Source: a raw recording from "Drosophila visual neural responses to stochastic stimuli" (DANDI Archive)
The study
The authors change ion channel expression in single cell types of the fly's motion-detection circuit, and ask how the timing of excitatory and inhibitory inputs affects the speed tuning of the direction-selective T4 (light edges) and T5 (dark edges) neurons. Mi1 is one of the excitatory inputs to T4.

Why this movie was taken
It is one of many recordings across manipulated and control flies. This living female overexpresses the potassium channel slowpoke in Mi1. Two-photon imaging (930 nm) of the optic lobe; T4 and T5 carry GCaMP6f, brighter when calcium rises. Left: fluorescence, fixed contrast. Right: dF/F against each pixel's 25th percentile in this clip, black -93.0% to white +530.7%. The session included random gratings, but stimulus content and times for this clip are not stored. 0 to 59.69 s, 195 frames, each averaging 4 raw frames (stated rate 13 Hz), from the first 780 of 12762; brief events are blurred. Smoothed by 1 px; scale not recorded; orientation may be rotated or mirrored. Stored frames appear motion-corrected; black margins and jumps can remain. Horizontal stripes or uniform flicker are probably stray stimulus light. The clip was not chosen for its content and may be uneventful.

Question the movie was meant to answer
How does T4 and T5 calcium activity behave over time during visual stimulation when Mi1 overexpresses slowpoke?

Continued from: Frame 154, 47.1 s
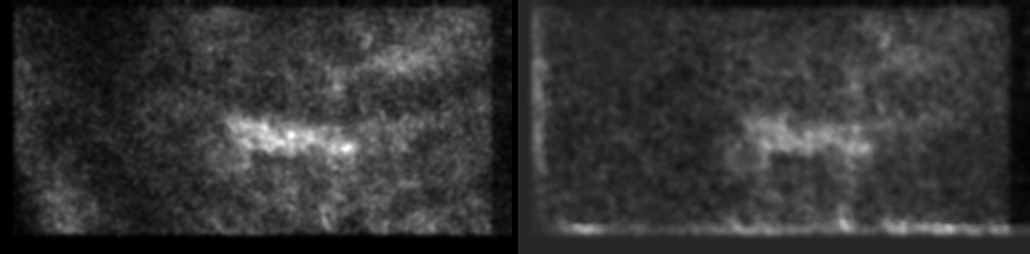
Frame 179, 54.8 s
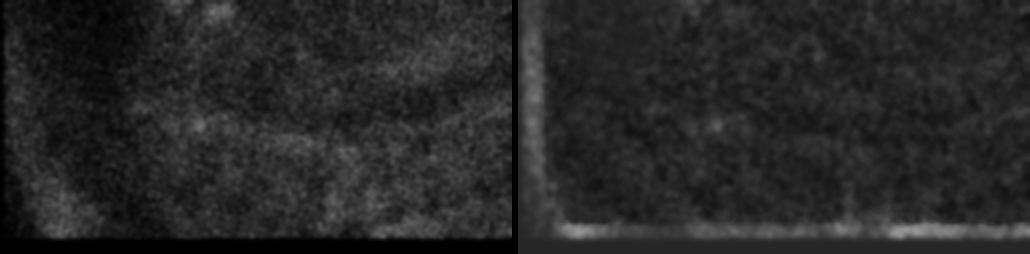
The active T4/T5 layer falls back to resting calcium and stays there, because excitation has passed and calcium is extruded and buffered. Its inner stretch is still bright at 47.4 s, has lost most of its excess by 47.7 s and is only slightly raised by 48.3 s. A weak remnant or small new rise at the end of the row is seen from 48.6 to 49.5 s and has largely gone by 51.1 s.

The same layer remains recognisable as a dim band beside the dark gap through 54.8 s, with dF/F near zero. This favours real calcium loss over the neurites leaving focus, though subtle focal drift remains possible.

As the row fades, a thin diagonal layer beside the corner tissue brightens. It peaks at 47.7 s, well above its level before the sweep, and decays by about 49.5 s; the rise remains when the image shift is removed, so the sweep probably reaches this layer last. One small spot stays weakly raised from 53.5 to 54.8 s, perhaps slight local calcium entry. The long quiet shows that activity is intermittent. Control flies are equally quiet from about 51 s, so it probably reflects a gap in effective stimulation rather than slowpoke.

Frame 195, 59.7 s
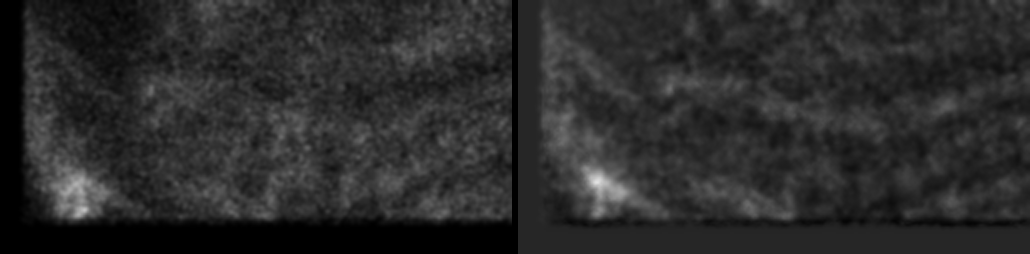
Most T4/T5 neurites stay at resting calcium until about 58 s, so little effective excitation is reaching them. The small raised spot at 54.8 s fades within about 1.5 s, too weak and brief to count as a clear event.

The corner tissue then starts a new bout. Its GCaMP6f signal edges up at 58.8 s while the borders hardly move, jumps at 59.1 s and is nearly twice its resting level by 59.7 s. The image shifts inward at 59.7 s, but the rise is already present before that and remains when the shift is removed, so it is probably calcium entry; a focus change confined to this corner is less likely. It resembles the corner activity of 10.2 s, which came just before a sweep, but the recording ends before any sweep could follow. The curved bands across the neuropil at 59.7 s are shifted layers, since their raw fluorescence does not rise.

Over the minute, T4/T5 activity appears as bursts and sweeps separated by quiet periods. Control flies follow nearly the same timetable, their last bout also starting between 57 and 58 s, so these events are probably visually driven. Neither speed tuning nor a slowpoke effect can be read from them.

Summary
T4 and T5 compare excitation and inhibition from neighbouring points in space to detect motion, then send retinotopic axons to direction-specific lobula plate layers. Extra slowpoke in Mi1 should alter the timing of one excitatory input to T4. Here T4/T5 calcium is intermittent and local. A streaked cluster raised at 0 s is quiet by 1.2 s. Corner tissue becomes active at 9.8 to 11.4 s, and a sweep then crosses the neuropil from 11.4 to 13.5 s and clears over the next second. One wavy group flares at 19.1 s. Further sweeps occur from 23.7 to 25.8 s, 33.2 to 35.7 s and 45.5 to 47.7 s, consistent with excitation crossing neighbouring neurites and calcium being cleared behind it. Between them most neurites rest, notably from 28.0 to 32.9 s and 51 to 58 s. At 58.8 s the corner tissue starts to brighten again. The frame jumps are mostly shifts of the image: the layers shift with the frame border, so the brain is nearly still under the scan. Curved dF/F bands, as at 26.8 s, are displaced layers. Small focus changes cannot be excluded, especially near 12 s.

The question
The movie answers it partly. T4/T5 neurons in this slowpoke-in-Mi1 fly still show strong, brief calcium rises, each confined to part of the imaged neuropil and usually back near rest within one to two seconds, and the activity travels through neighbouring neurites. Five other flies, three of them controls and two with the same manipulation, show bouts at nearly the same times, with sweeps mostly in the same directions. Chance alignment is unlikely: the mean correlation between flies is 0.59, above any of 5000 random time shifts. The bouts are therefore probably visual responses to a shared stimulus timetable, and the manipulation does not abolish them. What speeds the cells prefer, and whether slowpoke changes amplitude or tuning, is not shown: stimulus content is missing, T4 and T5 are not separated, and a few flies viewed in different optical sections do not allow a fair comparison of size.

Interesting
1. The main bouts centre near 12, 24, 35 and 47 s, about 11 to 12 s apart, and a fifth begins near 59 s. Since control flies share this timetable, a stimulus sequence is likelier than an internal or movement rhythm. Confidence is fairly high. Aligning the full recording to stimulus logs, and imaging in darkness, would test this.

2. The sweeps run toward the far field edge at 12 and 24 s but inward at 34 and 46 s, and the other flies mostly reverse in the same way. A bar or edge moving first one way and then the other would explain it. Confidence is moderate. Gratings or edges in known directions, with volumetric imaging to assign layers, would separate this from differently tuned layers taking turns.

3. The corner tissue responds strongly in the bouts near 12 and 35 s but weakly in those near 24 and 47 s, in this fly and in all five others. Each pair contains one sweep in each direction, so direction is not what separates them. Contrast polarity could: if the corner holds the dendrites of only one cell type, light and dark edges would drive it unequally. Confidence is low. Separate T4 and T5 labels with light and dark edges shown alone would test this.

